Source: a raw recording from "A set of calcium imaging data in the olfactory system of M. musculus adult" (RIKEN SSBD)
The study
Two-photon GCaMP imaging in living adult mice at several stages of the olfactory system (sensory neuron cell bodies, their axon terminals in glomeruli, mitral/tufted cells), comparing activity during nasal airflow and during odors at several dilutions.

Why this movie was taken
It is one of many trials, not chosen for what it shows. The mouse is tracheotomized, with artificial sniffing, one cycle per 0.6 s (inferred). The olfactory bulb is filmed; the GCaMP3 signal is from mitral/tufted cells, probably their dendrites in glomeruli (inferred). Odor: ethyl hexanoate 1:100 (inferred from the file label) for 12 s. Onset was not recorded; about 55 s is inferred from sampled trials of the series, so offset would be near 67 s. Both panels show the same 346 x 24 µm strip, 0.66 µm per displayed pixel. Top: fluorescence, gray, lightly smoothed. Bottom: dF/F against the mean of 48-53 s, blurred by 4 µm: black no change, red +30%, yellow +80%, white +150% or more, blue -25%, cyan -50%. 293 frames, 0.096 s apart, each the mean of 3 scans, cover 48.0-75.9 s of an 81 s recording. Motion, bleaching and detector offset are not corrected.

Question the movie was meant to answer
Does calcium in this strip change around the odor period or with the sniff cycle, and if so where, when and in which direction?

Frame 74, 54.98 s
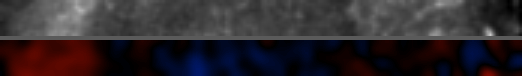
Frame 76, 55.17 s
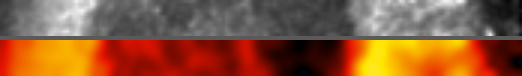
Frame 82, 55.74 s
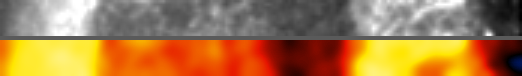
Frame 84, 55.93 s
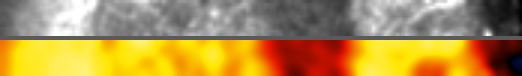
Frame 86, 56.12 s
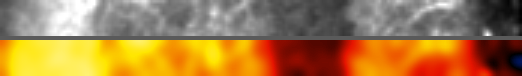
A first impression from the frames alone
The most strongly excited tuft patch is the only one driven below baseline while its neighbors still answer the odor. Seen: both tuft patches light up at 55.17 s. The smoother one holds a plateau near 90-100% through 56.69 s, collapses to about 30-40% by 57.55 s, is at or below baseline in its core at 59.08 s, and stays about 20% low until 67.01 s. The threaded patch keeps pulsing throughout. The patch that is most fully and continuously driven is the one later silenced, and its airflow rhythm almost disappears too. Established: sustained mitral/tufted suppression can follow reduced glutamate input or feedforward inhibition. Inference: the plateau, rapid collapse and lost airflow response suggest over-driven sensory axons (adaptation or depolarization block), but self-recruited inhibition in that glomerulus fits as well. Notes say a second trial repeats it.

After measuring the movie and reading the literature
A glomerulus lit by odor then falls silent
In two of two trials from one spot, one patch of mouse smell-relay dendrites lit up brightly at the start of a 12-second strong odor, sank below its resting level about four seconds later and nearly lost its airflow rhythm, while the patches beside it kept answering.

The cause is untested here: no sensory-terminal imaging, dilution series or blockers were available. What can be counted is one patch of five, in two of two trials of one strip.

Each patch is probably the dendritic tuft region of a glomerulus (inferred). Before odor, all follow the artificial sniff at 1.67 Hz, the left patch, A, most strongly (ripple about 0.16). Ethyl hexanoate lights A and the threaded patch E first. E then answers every sniff for 12 s, with ripple of 0.26-0.33. A rises to the highest sniff-averaged level with half its resting ripple, falls with a time constant of 1.5-1.7 s, crosses baseline at 58.8 / 59.4 s and sinks until the odor ends. It stays low for about 5 s more, then overshoots. The two trials correlate at 0.955.

The observation is sound, with corrections. The fall is graded, not a collapse. A's lead in excitation is slight at single peaks. E also drops below baseline and nearly loses its rhythm after offset, so A is unique only during the odor.

The remaining ripple in A is reversed. In 22 of 22 late-odor cycles it lies more than 90 degrees from each neighbor, against 2 of 20 baseline cycles for B and none for C, D or E; motion regression leaves it unchanged. It is not detectable at A's far-left edge, and the phase after the odor is too uncertain to claim.

Frame averaging and display cannot produce this: the border is sharp, neighbors are intact and the change reverses. Spot contrast falls a little, so a small focus change remains possible. The short excerpt hides full recovery.

My preferred account is lost sensory drive to a sensitive glomerulus (about 55%); inhibition recruited by odor is the main rival (about 35%), and it explains the reversed rhythm equally well. Published glutamate imaging favors input loss: suppressed tufts nearly always had suppressed input, and strong esters lost sniff coherence. Inhibition models explain why sensitive glomeruli give less at high concentration. Silencing after bursts is documented in sensory neurons lacking OMP, but control neurons resisted it, so depolarization block is conjecture. The first reader's interpretation is only partly supported.

The nearest opened paper, PMC8059884, already describes excitation followed by suppression. What is left is the long below-baseline course and the reversed remnant in this one patch. The likely source paper could not be read and may plot this trial. A dilution series with simultaneous terminal imaging would separate lost input from inhibition.

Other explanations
1. Feedforward or lateral inhibition of the tufts, including presynaptic inhibition of axon terminals: about 35%. For: the residual rhythm is reversed against all four neighbors in 22 of 22 cycles; non-monotonic glomeruli tend to be more sensitive and were modeled by intra- and interglomerular inhibition (PMC11908152). Against: nearby patches under the same lateral network stay excited; slow drop (tau 1.5-1.7 s); little support for tuft suppression without input loss. A mixture is likely. Test needed: terminal or glutamate imaging with tufts; not available.

2. Mitral/tufted intrinsic depolarization block or after-hyperpolarization: about 6%. For: a high plateau with little ripple precedes the fall; E undershoots after offset. Against: a blocked, depolarized tuft should not show low calcium, and the dip deepens for 8 s.

3. Focus or motion, bleaching, hemodynamics, display: about 4%. For: slightly lower spot contrast. Against: confined to one sharply bordered patch, reversible, repeats, unchanged by motion regression. A slow blood-volume contribution to part of the dip is not excluded.

4. GCaMP3 saturation or clipping may flatten the plateau ripple (5.5% of A pixels clipped) but cannot give values below baseline.

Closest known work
Nearest opened: PMC8059884 (passages and two long sections): glutamate imaging on mitral/tufted tufts. Same: biphasic excitation-suppression (3.5% of responding pairs), input suppression accompanying tuft suppression, concentration-driven adaptation and loss of sniff coherence, stronger adaptation in the most sensitive glomerulus. Left as new: an 8-s-long below-baseline course within a 12 s odor in one glomerulus, and the reversed residual rhythm, not mentioned in the passages read.

PMC11908152 (opened, passages): non-monotonic mitral/tufted glomeruli are more sensitive. Same: strong odor gives less output in sensitive glomeruli. Differs: concentration axis, stated not to be rapid adaptation.

PMC7198493 (opened, passages): sensory neurons lacking OMP are silenced after burst firing by sustained depolarization. Same: burst-then-silence motif, including for airflow. Differs: mutant; heterozygous controls resist.

PMC4585128 (opened, passages): a 30 s odor habituates later glomerular responses through the periphery. Differs: tests after, not during, the odor.

PMC12236928 (opened, passages): prolonged odor-evoked inhibition of mitral/tufted cells of late-activated glomeruli. Differs: A is an early one.

PMC5890244 (opened, passages): sister cells give a stereotyped early transient to the strongest ligand. Differs: spikes, first sniff.

Lecoq 2009 (PMC6666444), peripheral adaptation at high concentration: not open, known by citation only.

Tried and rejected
- Focus loss or drift: registration, spot contrast and template correlation do not support it; a small focus change is not fully excluded.
- Residual rhythm as scattered light from neighbors: rejected, since A's phase is opposite to B while the dark gap and dark edge follow E.
- Residual rhythm as motion: rejected by motion regression and by phase that is largely uniform across A columns.
- Raw phase comparison between trials: unsafe because a small frequency error accumulates; replaced by phase relative to neighbors in the same window.
- Absolute phase on a clock taken from the baseline: the clock differs from that of the odor window (1.656-1.660 against 1.666-1.673 Hz), so only the late-odor shift is indicative. On those clocks A moves by +85 to +143 degrees and B by -8 to -44, so most of the change is in A. The post-odor absolute phase is not usable: neighbors also drift by up to 137 degrees.
- An exponential fit to the post-odor recovery failed.
- Some movie 18 outputs of checks were truncated, so those artifact numbers and the E decay are for movie 19 only.
- Could processing create it? Each frame averages 3 scans, 6.3 frames per sniff; this slightly lowers ripple everywhere and cannot reverse one patch. The 4 um blur was avoided by using the gray panel. The excerpt leaves only 5 s of baseline and stops at 75.9 s, so full recovery and slow baseline drift are unseen; one plane cannot show whether A is a single glomerulus.

